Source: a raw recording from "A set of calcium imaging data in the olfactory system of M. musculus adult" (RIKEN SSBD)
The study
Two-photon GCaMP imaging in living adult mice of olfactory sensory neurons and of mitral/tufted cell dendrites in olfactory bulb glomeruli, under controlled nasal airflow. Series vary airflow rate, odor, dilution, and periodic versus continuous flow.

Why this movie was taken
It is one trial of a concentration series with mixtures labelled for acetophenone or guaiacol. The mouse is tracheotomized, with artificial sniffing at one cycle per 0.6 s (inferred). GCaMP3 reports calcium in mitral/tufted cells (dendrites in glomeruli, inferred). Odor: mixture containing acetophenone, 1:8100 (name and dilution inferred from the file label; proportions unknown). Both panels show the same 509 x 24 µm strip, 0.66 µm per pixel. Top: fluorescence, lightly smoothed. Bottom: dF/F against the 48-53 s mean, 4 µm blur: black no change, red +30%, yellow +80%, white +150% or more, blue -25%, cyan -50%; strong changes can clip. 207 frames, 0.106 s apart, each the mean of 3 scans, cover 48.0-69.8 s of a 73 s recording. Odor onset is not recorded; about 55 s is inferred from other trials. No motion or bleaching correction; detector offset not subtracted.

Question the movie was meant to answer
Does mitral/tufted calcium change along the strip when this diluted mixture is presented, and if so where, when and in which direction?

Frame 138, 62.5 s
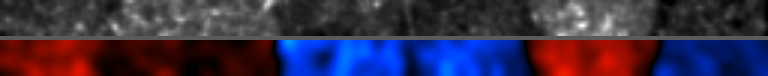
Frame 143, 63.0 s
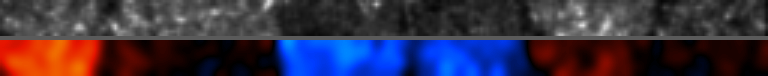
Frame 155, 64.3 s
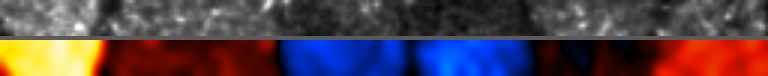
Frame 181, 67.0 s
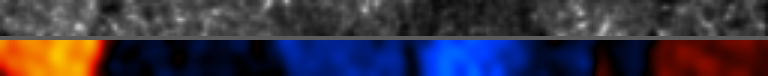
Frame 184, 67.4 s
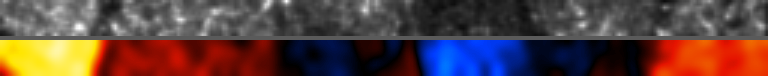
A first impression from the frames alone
Two glomeruli overshoot with each sniff after the probable odor offset, building over 2-3 s. Seen: left-end tufts had run down to slightly below baseline by about 62.3 s. They then pulse to about +17, +40, +70, +100 and +115% (65.0 s) on successive sniffs, and peaks are still near +80% at 69.2 s. The right end goes from excitation to about 20% suppression, then to pulses near +40%. Both return to plain-airflow timing. Known: GCaMP3 sums over sniffs, but its decay lasts well under a few seconds, so the indicator alone should not cause a 2.5 s build-up. Inference: the response to airflow is amplified after odor, while desensitization lifts and unmasks it. Lingering low-concentration odor on sensitive receptors is the main rival.

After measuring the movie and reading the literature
Smell-map spots rebound above baseline after odor
In one mouse, a spot in the smell map that had run down or gone silent during an odor came back pulsing above its pre-odor level in 3 of 3 trials, and a second spot did so in 2 of 3; the cause is untested, with lingering odor more likely than a boosted response to plain airflow.

No blank trial, odor trace, airflow pause or axon recording is available, so what follows establishes an event, not its cause.

The strip crosses six glomeruli whose mitral/tufted dendrites pulse weakly with each artificial sniff. Odor drives the left end hardest; it runs down to about baseline by 62.2 s. The right end is briefly excited, then held near -22% with no visible pulses. After the inferred offset at about 61 s both resume pulsing and grow sniff by sniff, the left to +117% near 65 s, the right to +43%, both still raised when the excerpt ends. The left overshoots in 3 of 3 trials of this mouse, the right in 2 of 3; after guaiacol the right is still 9% below baseline at 67-68.8 s.

Could processing make it? The dF/F colours clip the odor peak, not the overshoot. The gray panel inflates percentages, so I use the colour panel. Averaging three scans leaves about 5.7 samples per sniff, which can shift single peaks, but 3-sniff means rise far beyond pre-odor spread. Drift, focus and bleaching would not raise whole glomeruli with sharp borders while neighbours fall. The strip shows one slice in depth, and the excerpt omits 69.8-73 s, so duration is a lower bound. Indicator decay of about 0.4 s cannot stretch equal pulses over four sniffs.

Lingering odor is favoured modestly. Tripling acetophenone delays 4 of 5 recovering glomeruli, by 0.56 s at the right end but only about one frame at the left, with no delay in the second; one trial per dose. The fifth glomerulus keeps 80-126 ms of odor-like phase in the main movie and more after guaiacol. Against it: that phase largely fades by 68 s after acetophenone 1:2700, the third glomerulus is promptly back at airflow timing in both acetophenone trials, and the overshoot pulses sit near airflow timing.

Amplified airflow response remains open. Pulse size and mean scale roughly together, but this rests on an unknown detector floor, and timing drifts 30 ms late in the main movie. Disinhibition is possible: the second glomerulus, mainly suppressed by odor, ends 5-9% high in all three trials. I give 45-50%, 22% and 15%.

The source paper could not be read. The nearest opened work, PMC6768483, reports sensory glomeruli responding at odor removal, with pressure as a cause; rebound after odor inhibition is also known (PMC3578271). What remains is a multi-sniff overshoot from silence or run-down in one mouse. It is a new case of a known kind.

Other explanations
1. Amplified response to plain airflow, the first reader's idea (about 22%). For: near-airflow timing; pulse amplitude and mean scale together within the floor uncertainty (left x5.7 against x3.4-5.9, x6.5 against x3.8-6.5, x2.1 against x1.9-2.4 in the three trials; right x1.66 against x1.7-2.2 and x1.93 against x1.9-2.5); depth before/after in the main movie 0.21-0.25/0.21-0.24 left, 0.34-0.35/0.29-0.30 right. Against: the match depends on an unknown detector floor; right depth falls slightly; troughs rise too; timing drifts 30 ms late in the main movie; the right end fails to overshoot after guaiacol; nothing isolates airflow.
2. Network disinhibition or rebound (about 15%). For: the fourth glomerulus is silent to the end in 3 of 3 trials and the third is suppressed; the second, never clearly excited, ends slightly high in 3 of 3 (+5 to +9%). Against: the fourth is equally silent after guaiacol without a right-end overshoot; the third recovers while the ends stay high; the second's effect is small.
3. Flow or pressure step at valve closure (about 5%). For: known elsewhere (PMC6768483). Against: recovery times differ between glomeruli within a trial and with odor and dilution.
4. Slow baseline drift or arousal-like state change (about 5%). For: no blank, and no second odor-free stretch. Against: pre-odor 3-sniff means vary under 2%, and glomeruli diverge in sign.
5. Indicator, motion, clipping, bleaching, sampling (under 5%): see full report.

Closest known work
NEAREST OPENED: PMC6768483 (passages). Sensory-axon glomeruli in the lateral bulb respond at odor removal, mainly at low concentration (50.6% of 149 responded more to removal than to onset at 0.1%, 9.6% at 1%); clean air with the same vacuum was used to separate pressure from odor. Same: post-odor glomerular response, mechanosensory candidate. Differs: sensory input, response at vacuum switch. Left as new here: in mitral/tufted dendrites, a sniff-by-sniff build-up over 2-3 s to above baseline, out of silence or run-down, outlasting 5 s.
PMC3578271 (passages): OFF responses in 2% of glomerular regions; rebound firing after odor inhibition in 4 of 7 juxtaglomerular cells. Makes rebound a known kind. Differs: no sniff-resolved build-up.
PMC8059884 (passages): glutamate input to mitral/tufted dendrites can return slowly after odor. Differs: no overshoot after run-down.
PMC6397952 (passages): mitral/tufted cells selective for concentration decrements, on the single-sniff time scale.
PMC4585128 (passages): 30 s odor lowers later odor responses for minutes; opposite sign, odor-tested.
PMC3610170 (passages): apparent offset responses from sniff bursts; artificial sniffing is steady here.
PMC13116878 (passages): airflow contributes to baseline glomerular activity.
PMC4672005 (passages): adaptation resembles a concentration decrease; cites an 'odor afterimage' paper (PMC3761593) that could not be opened, a lead only.
PMC8369031, PMC7335155, PMC9354957 (passages): nothing on this.

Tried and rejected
Indicator summation (equal pulses plateau in 1-2 sniffs). Motion, focus, duplicated frames. Phase as an odor/airflow test in the end glomeruli: inconclusive, since the right end has no measurable pulses late in odor and the left slides to within 25 ms of airflow phase by 60 s. Gray-panel relative changes: inflated by a clipped black level (implied constant about 0.23). My earlier 'about 20% above baseline' for the second glomerulus was in those units and is corrected to +5 to +9%. My earlier 'regains baseline' for the right end after guaiacol is narrowed: mean still -9%. More dilutions and blanks not offered. PMC3761593 and PMC3098702 not open.

